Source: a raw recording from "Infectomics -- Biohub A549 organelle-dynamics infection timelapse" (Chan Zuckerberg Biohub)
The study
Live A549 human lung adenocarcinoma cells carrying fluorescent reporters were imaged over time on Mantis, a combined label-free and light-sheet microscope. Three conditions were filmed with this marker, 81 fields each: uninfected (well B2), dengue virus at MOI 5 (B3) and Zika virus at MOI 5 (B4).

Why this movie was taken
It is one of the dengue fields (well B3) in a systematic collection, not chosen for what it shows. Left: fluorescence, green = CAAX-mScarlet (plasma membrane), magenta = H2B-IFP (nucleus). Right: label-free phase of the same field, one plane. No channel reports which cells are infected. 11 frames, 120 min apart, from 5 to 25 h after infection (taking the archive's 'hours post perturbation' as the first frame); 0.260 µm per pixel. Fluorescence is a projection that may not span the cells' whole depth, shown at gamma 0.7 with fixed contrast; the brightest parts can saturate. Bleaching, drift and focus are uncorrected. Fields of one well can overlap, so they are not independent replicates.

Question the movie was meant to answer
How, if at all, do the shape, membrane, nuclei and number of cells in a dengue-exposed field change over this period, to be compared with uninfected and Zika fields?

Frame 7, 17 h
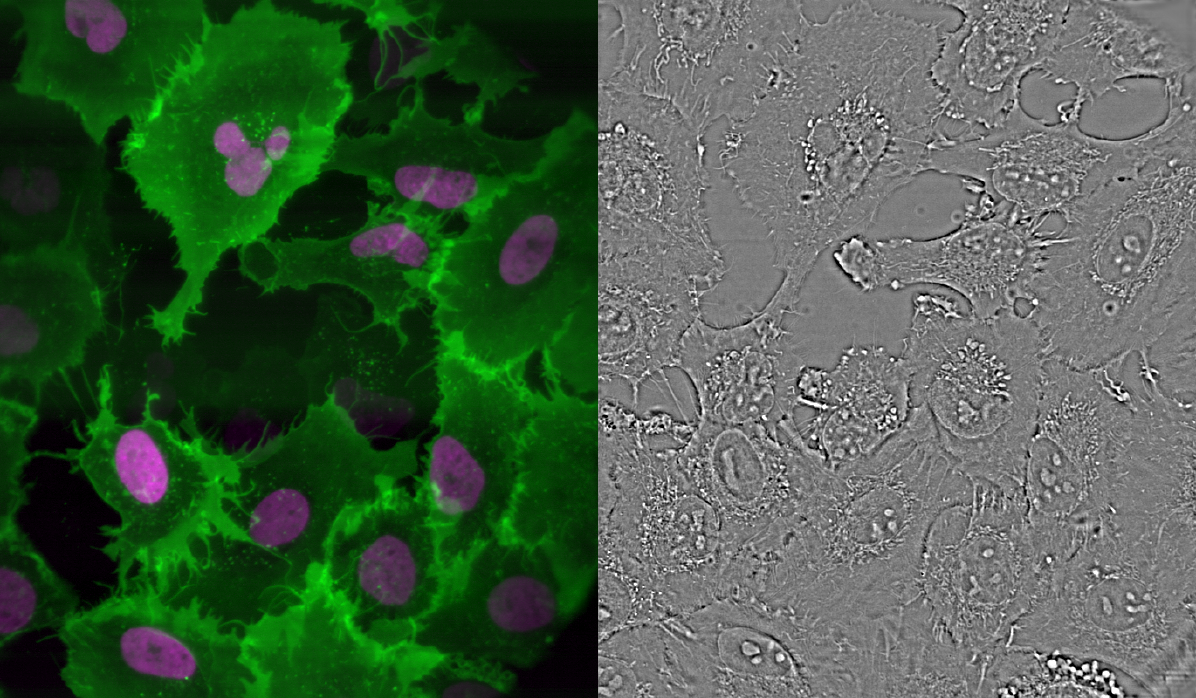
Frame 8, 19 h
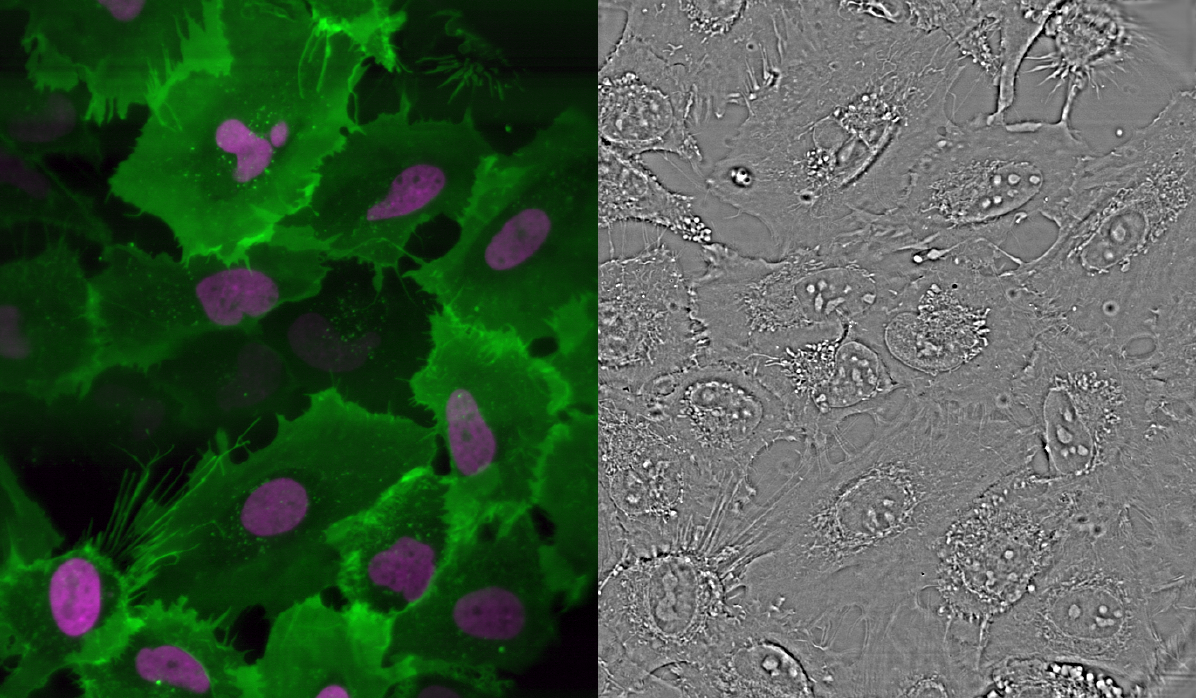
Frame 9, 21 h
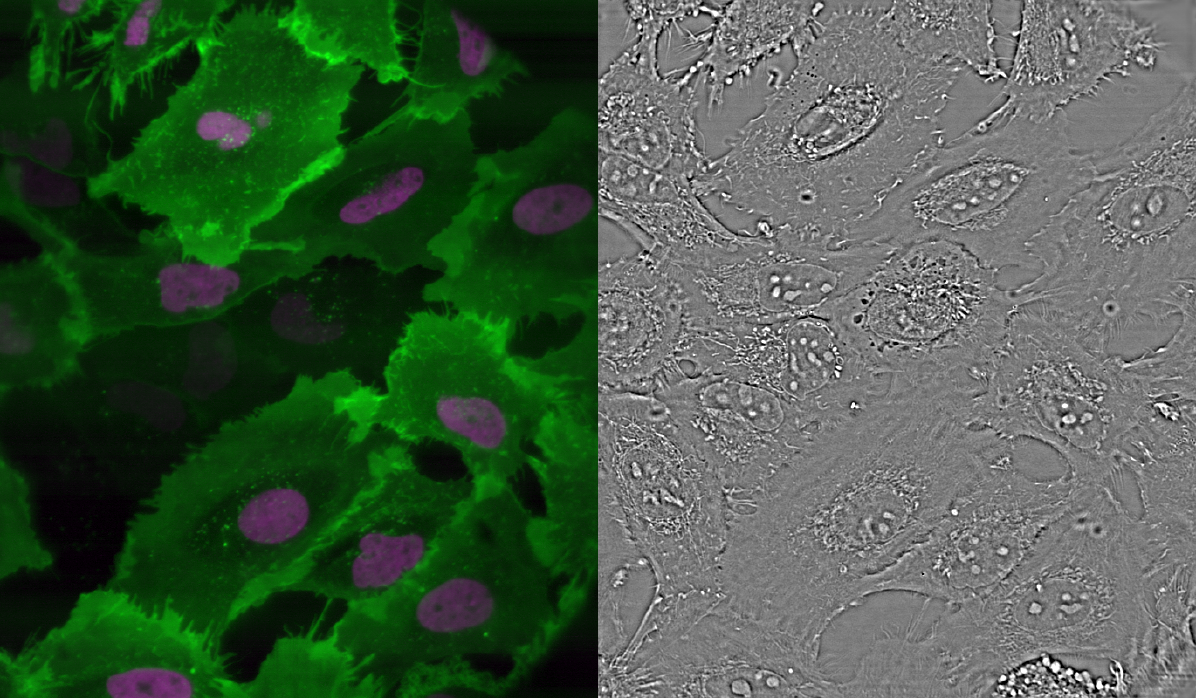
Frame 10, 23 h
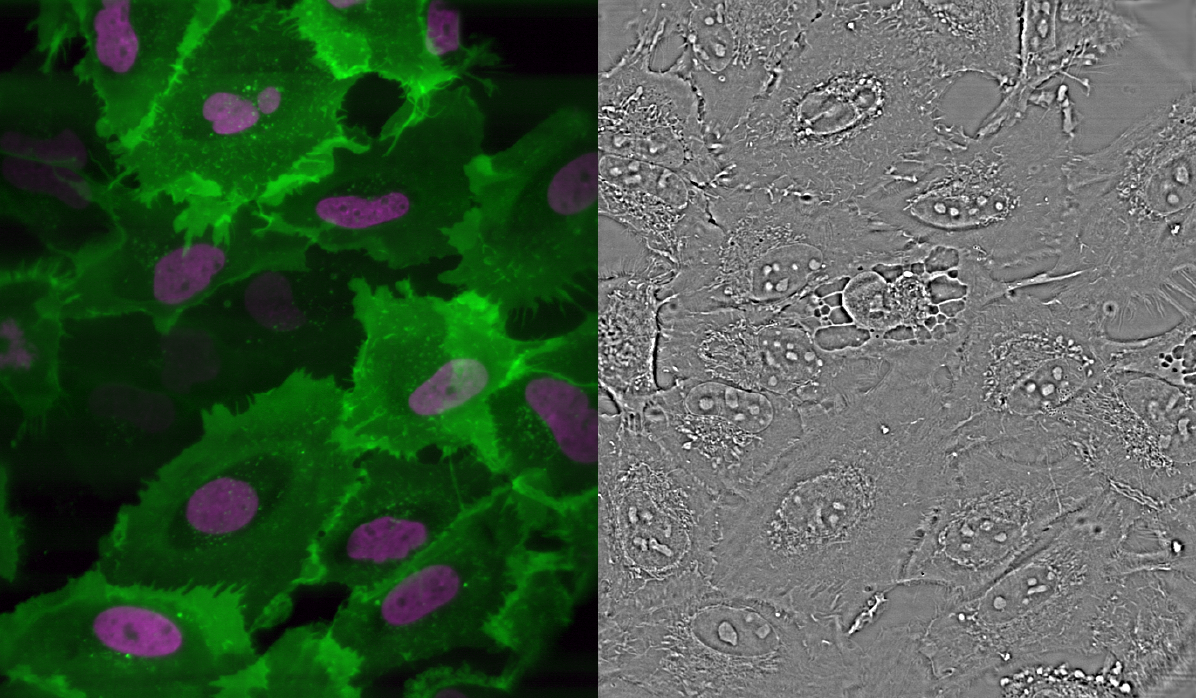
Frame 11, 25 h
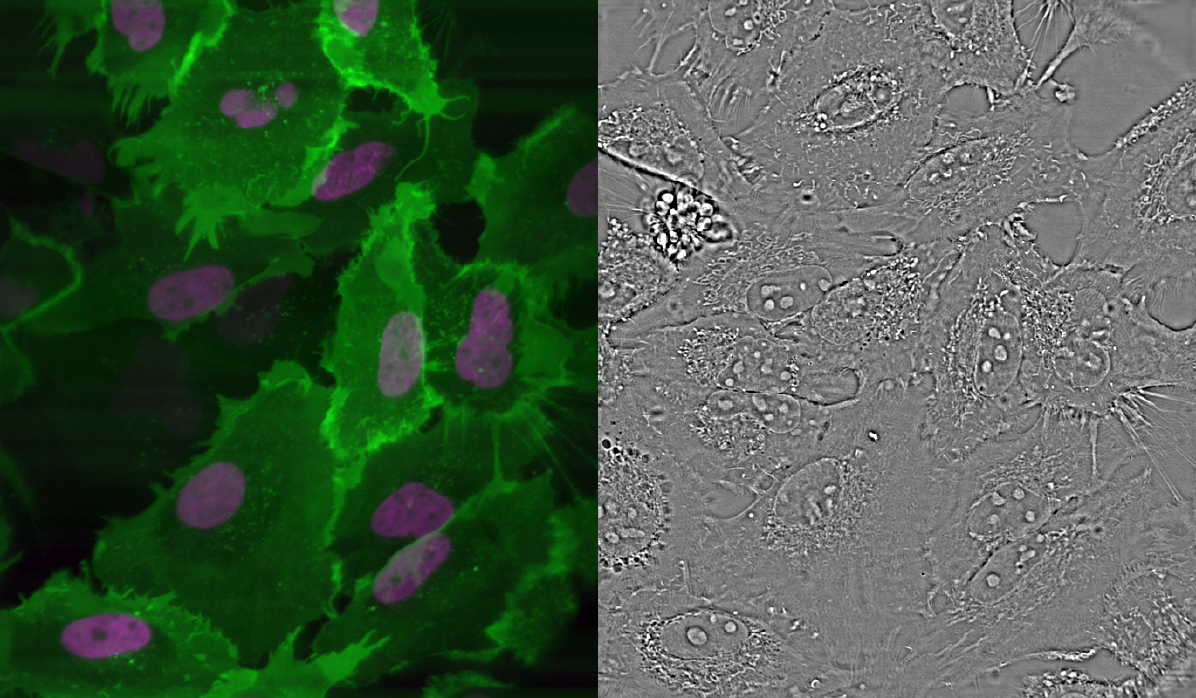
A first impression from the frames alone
Massive vacuolation that appears and resolves within about four hours in an attached cell. Seen: phase shows granules and a few small vesicles at 21 h, large clear packed compartments flanking the nucleus at 23 h, and only granules at 25 h. The dim H2B never condenses. Known: paraptosis-like vacuolation in flavivirus infection is usually described as leading to death. Inference: reversal fits a macropinocytic or endolysosomal burst, or a transient ion or pH imbalance, better than terminal ER damage. The cause and any link to dengue are open, and two-hour gaps leave the identity at 25 h probable rather than certain.

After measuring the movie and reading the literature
Virus-exposed cells fill with vacuoles, then clear
In a dengue-exposed field one attached cell filled with large clear vacuoles and had lost them in the next image two hours later; a Zika-exposed cell did so more slowly, a second Zika cell did not clear, and three uninfected fields showed nothing comparable.

What could not be tested comes first: no channel marks infection, ER or lysosomes, the phase is one plane, sampling is two-hourly, there is one well per condition, and no automatic measure separated virus-exposed from uninfected fields. Those comparisons were made by eye, unblinded.

In this dengue-exposed field one dim, attached cell has a few small vesicles at 21 h, a packed network of large clear compartments round its nucleus at 23 h, and only granules at 25 h. Closed lumens in a fixed window go 0, 0, 2, 7, 0 from 17 to 25 h. Local texture falls back only in part. Weak H2B, nuclear shape and CAAX puncta support one cell throughout, and the other dim neighbours are accounted for. Texture elsewhere is unchanged between 23 and 25 h, so a field-wide focus change or the projection did not create the loss; a height change in this one cell remains possible. The fluorescence projection has no part in the phase result.

Vacuolated cells occur in 3 of 3 virus-exposed movies and 0 of 3 uninfected, where none was seen among 61 H2B objects at 23 h or 61 at 25 h. Of three cells followed after onset, two cleared: this one and a Zika cell that was normal at 17 h, vacuolated at 19-23 h and cleared at 25 h. The third, also Zika, stayed vacuolated to 25 h. The lumen count missed the cleared Zika cell's vacuoles at 19 and 23 h, so that case rests on the pictures. A link to virus exposure, which the first reader left open, is probable but not shown.

The reader favoured macropinocytosis or endolysosomal swelling. I lean to ER swelling, at about even odds: the lumens crowd the nucleus and show no clear CAAX rim in the target, but CAAX is dim there, and the Zika cell's walls are slightly brighter than its lumens. Reversal alone does not decide between them.

Loss is not recovery. The dengue cell clears in the last frame, and the cleared Zika cell is narrowed, with retraction fibres and a notched nucleus; both may be dying.

The nearest paper I opened reports transient vacuolation by BK polyomavirus, entry-stage, endolysosomal and slower. Flavivirus vacuolation is known, and for Zika described as leading to paraptosis-like death. What is left as new is the loss within hours in two dengue- or Zika-exposed cells. The key Zika paper could not be opened. The archive's 3D phase volumes and blinded counts over all 243 fields would test it.

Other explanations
1. Macropinocytic or endolysosomal swelling, the first reader's preference: about 30%. For: small peripheral vesicles precede the large ones; transient vacuolation is typical of acidic organelles; one CAAX ring in the target at 23 h. Against: no CAAX rim on the large lumens; perinuclear packing. Needs LAMP1, ER-lumen and dextran labels: not available.
2. Collapse of vacuoles on the way to death, not recovery (an outcome, compatible with either origin): about 35%. For: the cleared Zika cell is narrowed with retraction fibres and a notched nucleus. Against: the dengue cell stays attached with an uncondensed nucleus. No later frames.
3. Vacuoles moved out of the phase plane: about 10% for the dengue cell. For: one plane. Against: texture elsewhere unchanged; in the Zika cell nucleoli stay visible through gain and loss. The archive's 3D volume would settle it.
4. Replacement by a neighbour: about 5%. Against: checks.
5. Spontaneous, light-induced or well-specific vacuolation, not virus: about 25%. Against: 0 of 3 uninfected movies. For: one well per condition, few fields, unblinded counts.

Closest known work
NEAREST OPENED: PMC11581322 (passages read). BK polyomavirus causes transient vacuolation of kidney cells by time-lapse, from about 3 h and mostly gone by 36-48 h. Same: virus-induced vacuoles that disappear in living cells. Differs: DNA virus, very high MOI, entry-stage, endo-/lysosomal, slower. Left as new: loss in dengue- and Zika-exposed A549 cells, from 2 cells.

PMC5470047 (Monel 2017; tried, not in the open collection; known only through): Zika causes massive ER-derived vacuolation and paraptosis-like death, by time-lapse. Same morphology; whether it shows reversal was not checked, and this is the main gap.

PMC6971992 (passages read): review summarising that work.

PMC5342458 (passages read): review; separates transient from irreversible vacuolation; lists dengue and West Nile viruses as inducing vacuoles presumably from the ER. No reversal for flaviviruses in the passages read.

PMC7508361 and PMC9555206, passages read: vacuoles in Zika-infected myoblasts and neural progenitors by electron microscopy; no reversal in the passages read.

PMC8121593 (abstract only): dengue-associated vacuolation of blood monocytes; other cell type.

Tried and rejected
Detector 1, small dark blobs: target cluster 10, uninfected up to 14; fails. Detector 2, closed bright walls: highest in Zika (1275 px), but the target's 487 px lies below an uninfected maximum of 601; crops show non-vacuole structures and isolated vesicles in uninfected movies and debris in dengue. Detector 3, lumens between walls: clear rise and fall in the target, large values in the right-hand Zika cell (5255, 3809, 1353 px at 21, 23, 25 h, but also a false 1296 px at 15 h), and blind to the upper left Zika cell at 19 and 23 h. It was run in chosen windows only, so it does not compare conditions. Between-condition statements therefore rest on unblinded viewing. H2B objects are approximate cell counts. Frames 1-3 of all movies were viewed only as small pictures: no large vacuole networks seen, small ones would be missed.

